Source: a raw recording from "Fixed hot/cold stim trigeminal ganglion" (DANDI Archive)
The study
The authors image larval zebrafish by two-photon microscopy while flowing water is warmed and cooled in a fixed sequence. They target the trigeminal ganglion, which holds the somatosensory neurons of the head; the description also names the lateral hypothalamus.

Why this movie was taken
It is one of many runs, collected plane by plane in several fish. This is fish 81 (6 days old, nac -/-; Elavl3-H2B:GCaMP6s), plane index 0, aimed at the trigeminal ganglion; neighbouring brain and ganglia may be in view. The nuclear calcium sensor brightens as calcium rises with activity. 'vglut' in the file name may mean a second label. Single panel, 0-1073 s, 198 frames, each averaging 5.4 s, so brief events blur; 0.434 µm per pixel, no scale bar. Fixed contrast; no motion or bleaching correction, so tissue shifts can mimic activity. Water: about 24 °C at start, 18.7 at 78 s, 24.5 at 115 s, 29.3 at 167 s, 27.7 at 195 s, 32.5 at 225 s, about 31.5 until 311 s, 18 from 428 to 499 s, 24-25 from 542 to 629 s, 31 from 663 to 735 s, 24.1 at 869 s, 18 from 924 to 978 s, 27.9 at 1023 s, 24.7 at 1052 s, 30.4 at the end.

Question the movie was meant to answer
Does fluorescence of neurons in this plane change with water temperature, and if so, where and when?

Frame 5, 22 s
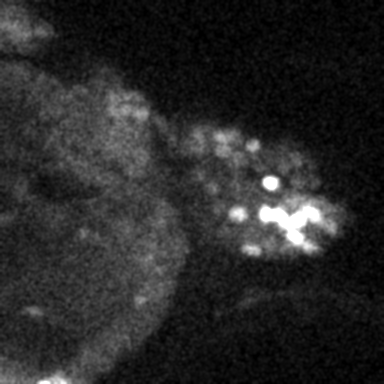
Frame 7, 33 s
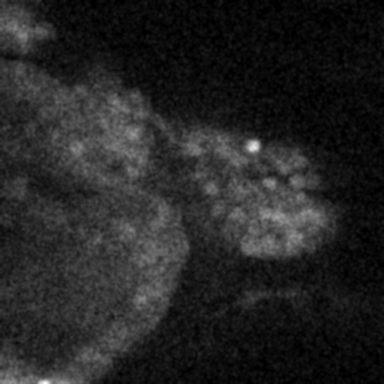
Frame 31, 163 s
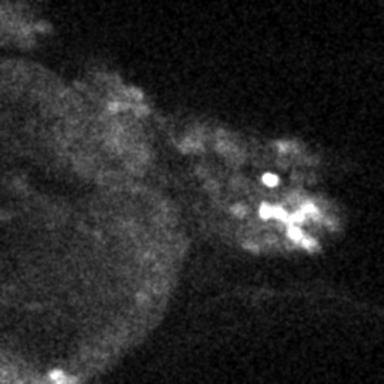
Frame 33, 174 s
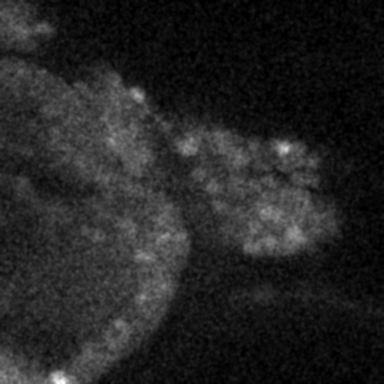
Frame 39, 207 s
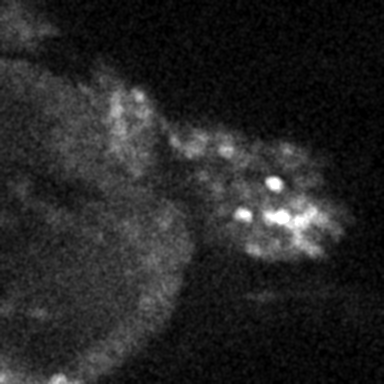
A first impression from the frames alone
Many outer-lobe bursts fall within seconds of a turning point in the water protocol. Seen (frames and notes): burst or single-cell flares occur at 16-22 s (just before the first cooling), 136 s (turn from slight cooling to warming), 202-207 s (mild cooling ended about 195 s), 316-321 s (hold ended 311 s), 637 s (hold ended 629 s), 741 s (hold ended 735 s) and 981 s (hold ended 978 s). The notes treat most of these as lacking a thermal trigger. Inference: a valve, flow or pump change at each switch may touch the head, and these mechanosensory or polymodal cells may report it, with warmth raising the gain. Turning points near 428, 499 and 924 s gave no common burst; cold could suppress these responses. Bursts at 251, 272, 681, 692 and 708 s do not fit. If true, the brightest 'warm' signal in the plane is partly a stimulus-delivery signal.

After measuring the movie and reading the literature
Ganglion bursts follow warmth, not protocol switches
Groups of nerve cells, probably in a larval zebrafish's face-sensing ganglion, flash together mainly in warm water and somewhat more often when the tissue shifts, while their apparent timing to switches of the water protocol did not repeat in five other recordings.

The turning-point idea fails replication: in five other recordings, 4 of 58 burst onsets fall within 12 s after the reader's turns, where about 6 are expected. The decisive tests, command times and isothermal switches, cannot be run from these data.

The bursts themselves are real. In the outer lobe of what is probably the trigeminal ganglion the same nuclei light together at 16-22, 136, 163, 206, 250, 272, 653, 691, 708, 740 and 996 s. Averaging over 5.4 s blurs them but could not create that repeated pattern. Two listed events, 637 and 981 s, are single-spot flares, and the first burst precedes its turn. In this movie 6 of 19 onsets follow the reader's turns where about 2 are expected, but those turns were picked from this recording. Some wider windows were nominally significant when pooled, without holding consistently across turn lists and controls. Ten of 22 turns gave no burst in any run, though few were expected there.

Warmth repeats: the rate rises from about 0.1 per minute below 23 °C to about 2.1 above 30 °C. The first warm ramp is therefore a shared burst time without any switch signal.

Movement repeats as a tendency. Brain tissue outside the ganglion is displaced more in burst frames in six of six recordings. At matched temperature, 24 of 75 onsets reach the top tenth of displacement, where 5.6 are expected. In most recordings brain pixels chosen in one half also follow the lobe in the other half; in one they do not. But 51 of 75 onsets lack such displacement, 42 of the 60 largest displacements lack a burst, and in the main movie's warm periods the link is near nil. Movement may explain some bursts; it does not explain all of them.

My reading, at about even odds, is that the fish moves more when warm and head afferents fire with the movement. Self-generated movement, its order relative to the burst, and touch as the modality are all untested. Direct warm activation and intrinsic bursting remain strong rivals: a published study saw strong spontaneous trigeminal transients in paralysed larvae, and none of its trigeminal neurons answered a water jet, which weighs against a flow trigger. Warmth shaping swim initiation is established.

The record has no command times, flow record or results, and no source paper was found. The stimulus-delivery claim is best treated as a post hoc coincidence. What remains is a caution, limited to six recordings from three fish: check movement before calling these bursts heat responses.

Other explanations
1. Fixed valve, flow or pump trigger (the reader's idea), about 7-10% as a substantial contributor. For: 6 of 19 main-movie onsets within 12 s after listed turns. Against: 4 of 58 in the other five recordings; no constant lag sign. Weak evidence only: ten of 22 major turns gave no burst in any of six runs, but temperature alone predicts only about 3 run-bursts there. Displacement near turns slightly exceeds that far from them in all six recordings (0.40-0.54 against 0.35-0.46 px), so a small mechanical effect is not excluded.

2. Direct warm-sensitive afferents, with movement a consequence or incidental, about 30%. For: steep rise of rate with temperature; 5 of 6 runs burst around the first warm peak near 166 s (1.8 expected, uncorrected p 0.008); most bursts lack large displacement. Against: bursts are brief and irregular during constant warm holds, and some occur at 22-26 °C.

3. Intrinsic spontaneous trigeminal transients or efferent drive, about 20%, overlapping. For: PMC10423815 reports strong spontaneous trigeminal transients in PARALYSED larvae. Against: displacement is raised in 6 of 6, though bursts could themselves evoke movement.

4. Tissue motion faking the brightening, under 3% for the strong bursts. Shifts of about 1 px cannot give lobe-mean rises of 0.5-1.2 dF/F in a repeated nuclear pattern (r up to 0.98). It could inflate weak events, but the displacement link is no weaker in strong ones.

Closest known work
Nearest, opened: PMC10423815 (passages read), two-photon GCaMP6s imaging of head ganglia in 4-day zebrafish. Same: trigeminal neurons respond to touch of the head skin and show strong spontaneous transients of unknown source; none responded to a 10 s water jet, which weighs against a simple flow trigger. Differs: larvae were paralysed; the passages read have no temperature series or movement link. Left as new: only the rate-versus-temperature relation and the partial displacement link.

Opened: PMC12151342 (passages read): temperature and its change guide swim initiation, and brain neurons mix temperature with behaviour. Differs: brain and behaviour, not ganglion bursts.

Not open: PMC5985529 (Haesemeyer 2018, heat-evoked swimming; title seen in a reference list).

Search openings only, not opened: PMC9522796 (partly correlated spontaneous activity in neonatal mouse trigeminal ganglion); PMC5499942 (mechanosensory feedback in zebrafish locomotion, spinal cord).

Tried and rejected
- Whole-frame displacement could be biased by the bright ganglion; not relied on.
- A first brain-only registration failed to run; the second was noisy, gave false 50-100 px shifts in fish 80, and showed the motion link clearly in only 2-3 of 6 recordings by circular shift (p 0.005, 0.048, 0.069; 0.15, 0.16, 0.60). Replaced by masked least-squares registration with known-shift tests, exact in five movies and approximate in fish 80.
- The pooled -13/+12 s test on each run's own points (58/77, circular p 0.001, temperature-matched p 0.03) uses unequal, dense breakpoint lists that cover about 60% of the time. With the 22 common turns it vanishes (42/77 against 40.0, p 0.37).
- The omnibus per-turn test (sum of squares p 0.0095, maximum p 0.15) is driven mainly by the cold trough near 79 s (slow rises, not bursts) and the first warm peak near 166 s.
- Brain sites A and B were picked because they correlate, so their peak times illustrate; the split-half test is the evidence.
- Lobe regions were drawn by hand. A large shift in fish 80 at about 180-240 s contaminates its lobe mean; a check leaves 170-245 s out.

